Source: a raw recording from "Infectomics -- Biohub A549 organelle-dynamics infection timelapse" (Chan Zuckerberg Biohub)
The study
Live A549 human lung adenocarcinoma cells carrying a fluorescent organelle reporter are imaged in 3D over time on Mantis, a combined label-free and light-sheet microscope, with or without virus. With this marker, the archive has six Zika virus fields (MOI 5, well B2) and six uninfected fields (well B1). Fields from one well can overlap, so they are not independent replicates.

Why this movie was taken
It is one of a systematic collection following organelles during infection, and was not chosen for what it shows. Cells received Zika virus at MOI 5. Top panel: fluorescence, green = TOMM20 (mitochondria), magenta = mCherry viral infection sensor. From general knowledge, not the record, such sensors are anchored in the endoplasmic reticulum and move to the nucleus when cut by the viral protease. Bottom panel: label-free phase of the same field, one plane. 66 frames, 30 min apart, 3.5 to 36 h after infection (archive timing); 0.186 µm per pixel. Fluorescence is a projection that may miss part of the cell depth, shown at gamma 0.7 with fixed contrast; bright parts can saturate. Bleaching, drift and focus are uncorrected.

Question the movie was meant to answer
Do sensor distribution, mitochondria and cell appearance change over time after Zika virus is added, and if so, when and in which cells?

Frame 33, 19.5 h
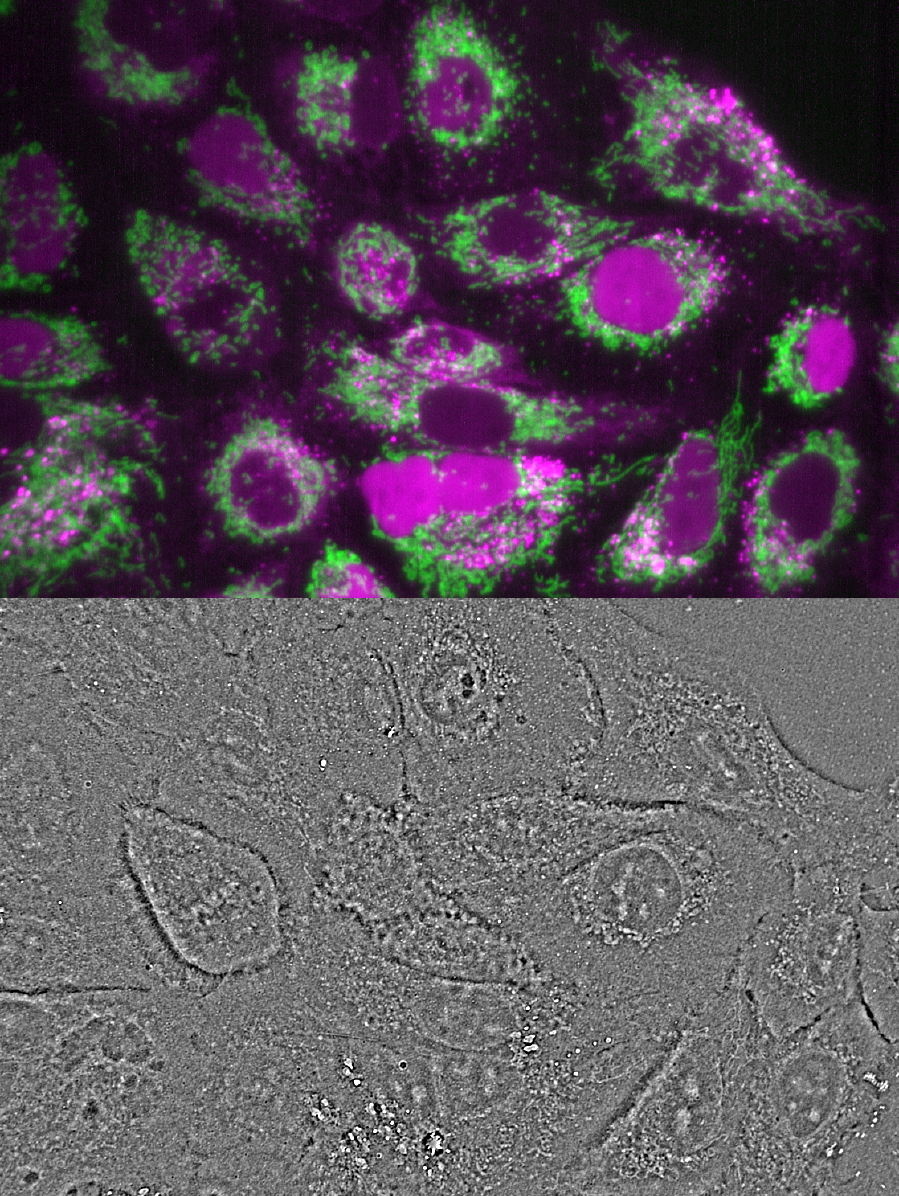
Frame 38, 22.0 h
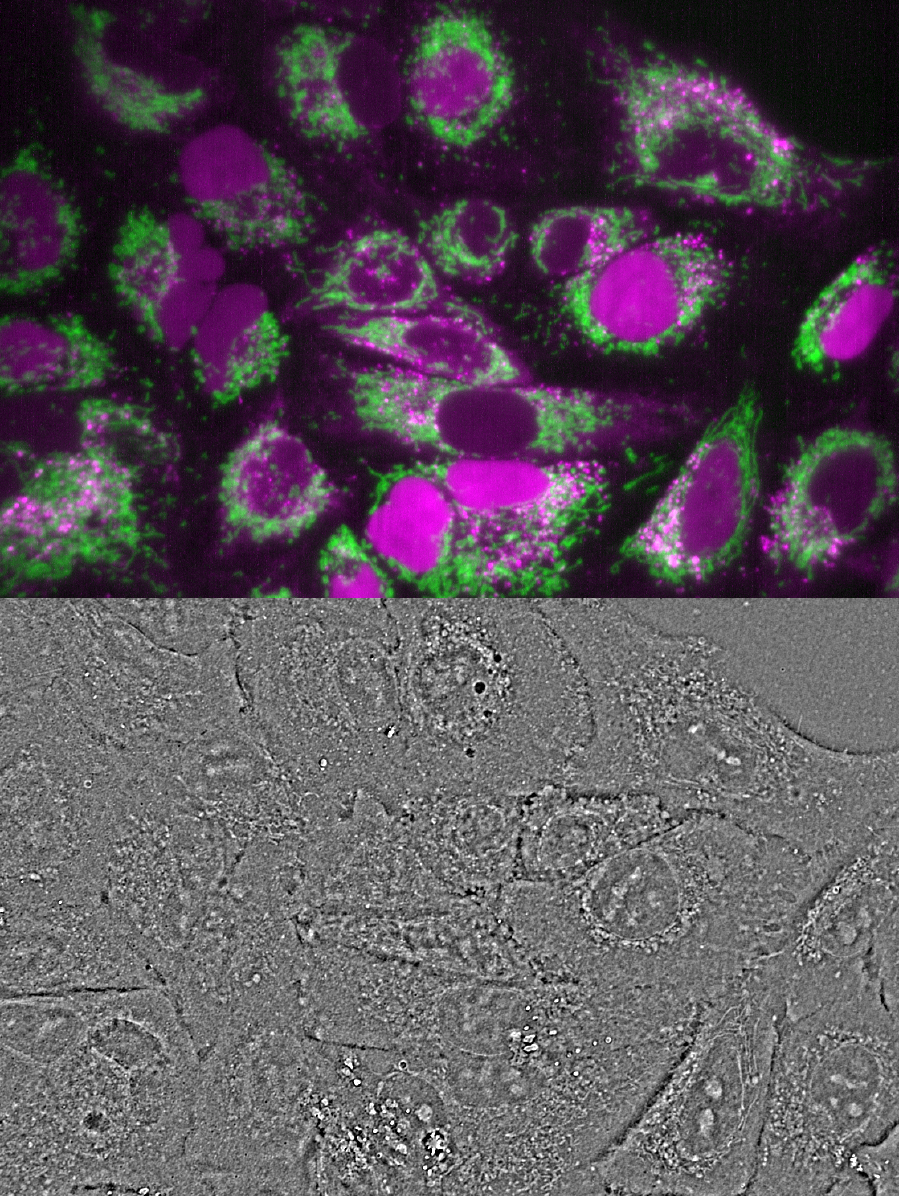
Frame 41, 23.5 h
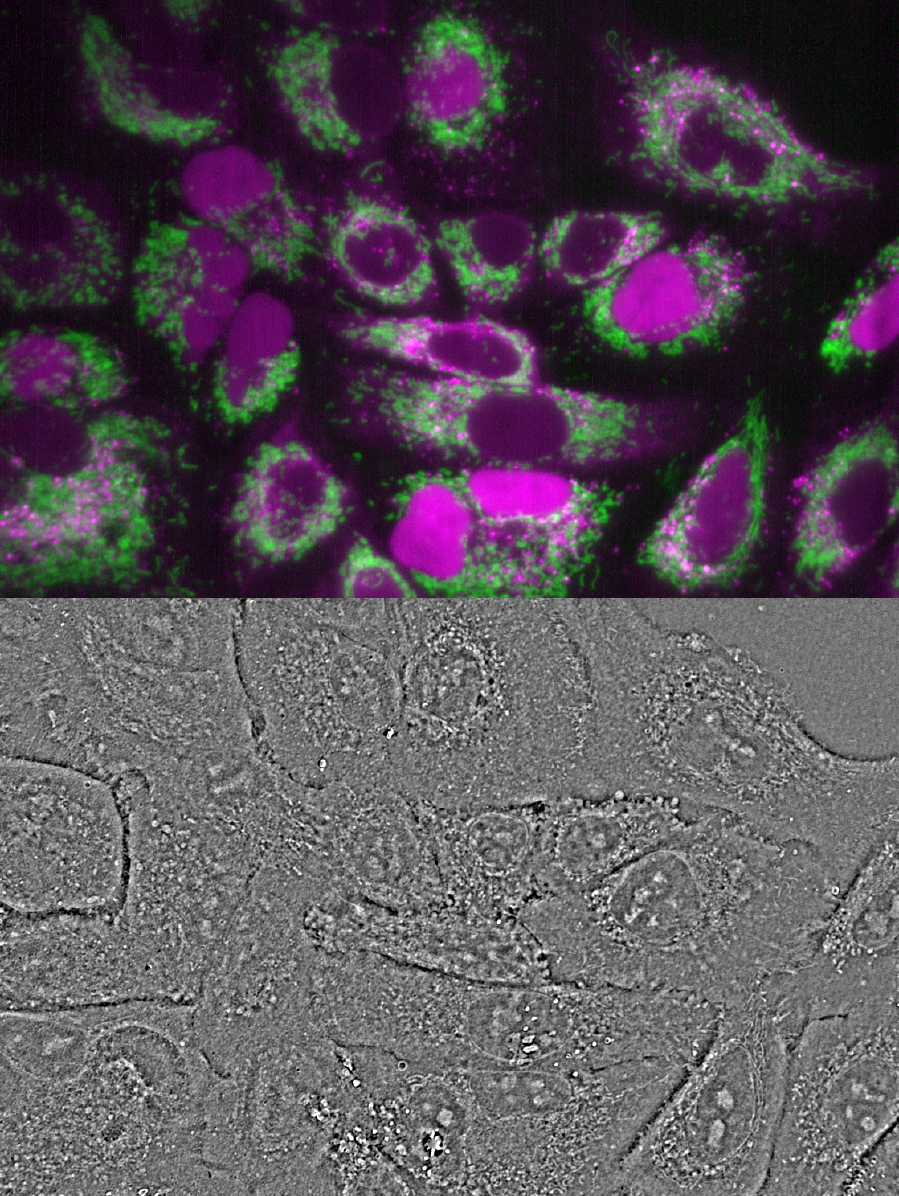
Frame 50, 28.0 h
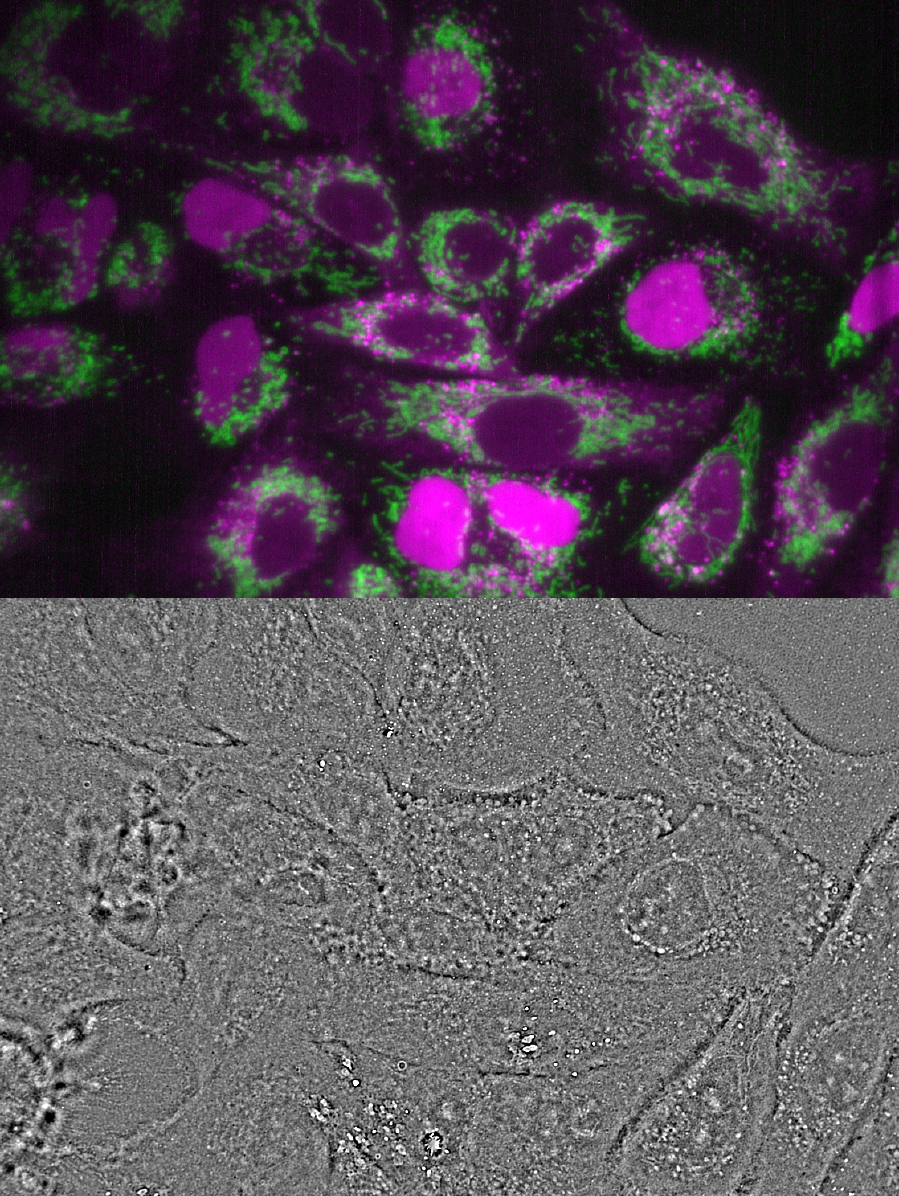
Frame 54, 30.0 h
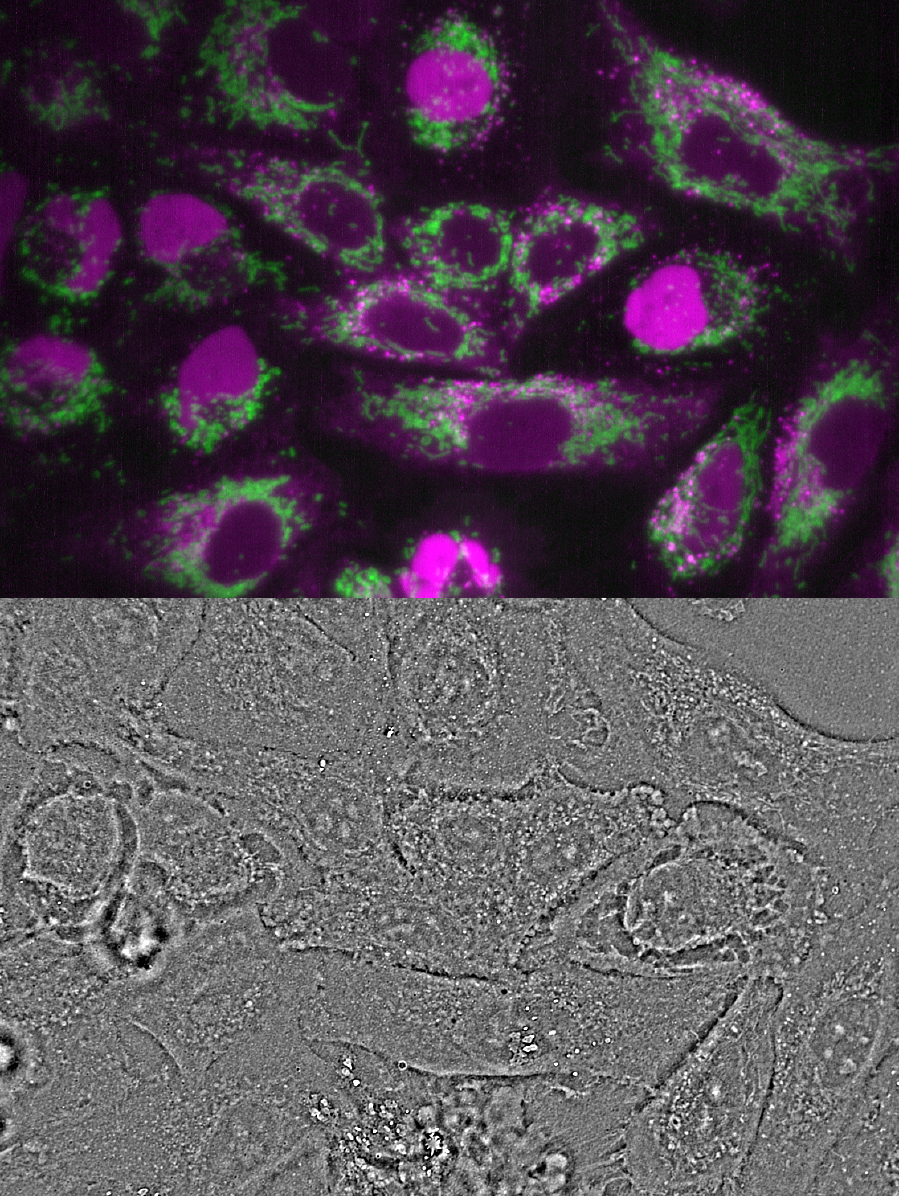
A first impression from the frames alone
A growing mitochondria-poor compartment may wedge the paired nuclei apart. Seen: the nuclei overlap until about 18 h, slide apart by 22 h, and from about 24.5 h a zone with few mitochondria opens beside and between them. By 28.5 to 29.5 h it is a clear space bounded by the two nuclei and a thin mitochondrial border. It appears roughly 8 h after the selective sensor rise and persists until the cell collapses. Established: flaviviruses remodel ER into perinuclear replication compartments. Inference: an expanding membrane mass could exclude mitochondria and push on nuclei; a vacuole or simple nuclear separation is also possible.

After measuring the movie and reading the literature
Some Zika-exposed cells clear mitochondria beside the nucleus
At about 26 hours after Zika virus was added, 11 of 46 scored cells, but 0 of 43 uninfected cells, had a patch beside the nucleus with few mitochondria, probably the virus's known membrane factory; in the one two-nucleus cell with such a patch, the nuclei had come apart before it grew large.

The tests that would settle this finding cannot be run here: there is no ER, dsRNA or NS3 label and no 3D stack. What follows separates what is seen from what is inferred.

Seen. In one binucleate cell with strong nuclear sensor, the nuclei overlap until about 19 h and are apart by 22 h. A patch poor in mitochondria opens beside and between them, growing unevenly from under 20 um2 at 22 h to 59 um2 at 29.5 h, just before collapse. It still holds a few ring-shaped mitochondria, sensor puncta and diffuse sensor at 2.5 to 3.7 times the level outside, but no more than the neighbouring cytoplasm. Phase shows smooth texture, similar to thin cytoplasm, and no vacuole rim. Surrounding mitochondria stay sharp, so a focus artefact is unlikely; the projection could hide a shallow lumen.

Similar patches occur in both other infected fields opened. At about 26 h, 11 of 46 cells in the infected well and 0 of 43 uninfected cells were scored positive (4 and 1 ambiguous). Scoring was partly blind, with one well per condition. Most sensor-bright cells lacked a clear patch: 7 of 21 with the brightest signal were positive, and 4 of 25 dimmer ones.

Inferred. The patch is probably the known perinuclear Zika replication compartment: one mass of compacted ER beside a bean-shaped nucleus (PMC8699624), growing from about 16 h to 50-300 um2 (PMC10754076), with mitochondria gathered nearby (PMC5915449). The published frequency, about 80%, is well above our 24%, which counts against a simple match, unless mitochondrial exclusion shows only large factories.

The wedge idea is weak. Nuclear centres moved from 13.9 to 17.8 um apart while the patch was small. Later the distance fell to 15.9 um at 25.5 h and rose again to 18.2 um as the patch doubled; its correlation with patch area is modest (0.50, p=0.06). The facing gap widened from 2.7 to 5.0 um, tracking patch area (0.77) and time even more (0.89), while both nuclei shrank by 16-23%. Their outlines did not become more dented. So the patch did not open the gap, and whether it later helped to widen it is undecided from one cell.

Neither the record nor the passages read describe this mitochondrial view of live cells or paired nuclei, a modest addition to a known structure. An ER or dsRNA stain would test identity; several infected and uninfected binucleate cells would test wedging.

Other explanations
(1) Fluid-filled vacuole or paraptosis-like swelling: about 8%. Against: diffuse sensor above outside level, no refractile rim, mitochondria and puncta in it. Out-of-focus signal above or below a lumen could mimic this. Round vacuole-like bodies in crop 26 look different.
(2) Centrosome/Golgi area or ordinary layout: about 7%. Against: uninfected juxtanuclear regions are usually full of mitochondria and puncta, 0 of 43 scored positive. The published viroplasm is associated with centrosome and Golgi, so the sites may coincide.
(3) Infection-related mitochondrial retraction, or passive space left as nuclei shrink and part, without a factory: about 8% for the zone. Similar zones occur in cells with one nucleus. For the widening gap this is the leading explanation.
(4) Focus, projection or display artefact: about 2%; mitochondria around it remain sharp over many frames, and it repeats in other cells.

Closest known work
Nearest: PMC8699624 (opened, passages read). ZIKV gathers the ER into one compact viroplasm beside the nucleus (23% of infected cells at 12 h, 79% at 24 h), with the nucleus typically concave next to it. Same: place, timing, nuclear bending. Differs: SNB19 cells; no mitochondrial exclusion or binucleate cell in the passages read.
PMC10754076 (opened, passages): live ER imaging; perinuclear main compartments of 50-300 um2 rise from 16 h and converge by about 28 h. Same: slow growth; our 59 um2 is at the low end and most earlier values are below it. Differs: ER marker.
PMC5915449 (opened, passages): factories along the nuclear edge, mitochondria aggregated nearby, by EM in Vero cells. Same: mitochondria bordering; differs: fixed.
PMC9640912 (opened, passages): ER-anchored sensor moves to the nucleus from about 8 h in dengue, correlated with perinuclear ER signal. No mitochondria.
PMC13517270 (opened, passages): NS3 alone makes a similar compartment beside the nucleus.
PMC8435300: not opened, abstract opening only. PMC5340982: tried, not in the collection.
Left as new: only the live mitochondrial view with a protease sensor, and one example between paired nuclei.

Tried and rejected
Automatic nuclear segmentation across movies failed on dim nuclei; replaced by hand-picked centres and shuffled, magenta-normalised crops. Scoring was only partly blind: bright nuclei stay recognisable, I had seen the fields, and nobody rescored. The first zone script picked wrong regions in several frames; replaced in a check. Splitting cells by sensor signal gave only a weak trend. Not done: onset timing in other cells, counting of bent nuclei, overlap between infected fields, binucleate uninfected cells as a separate group, the remaining two infected and one uninfected listed movies.

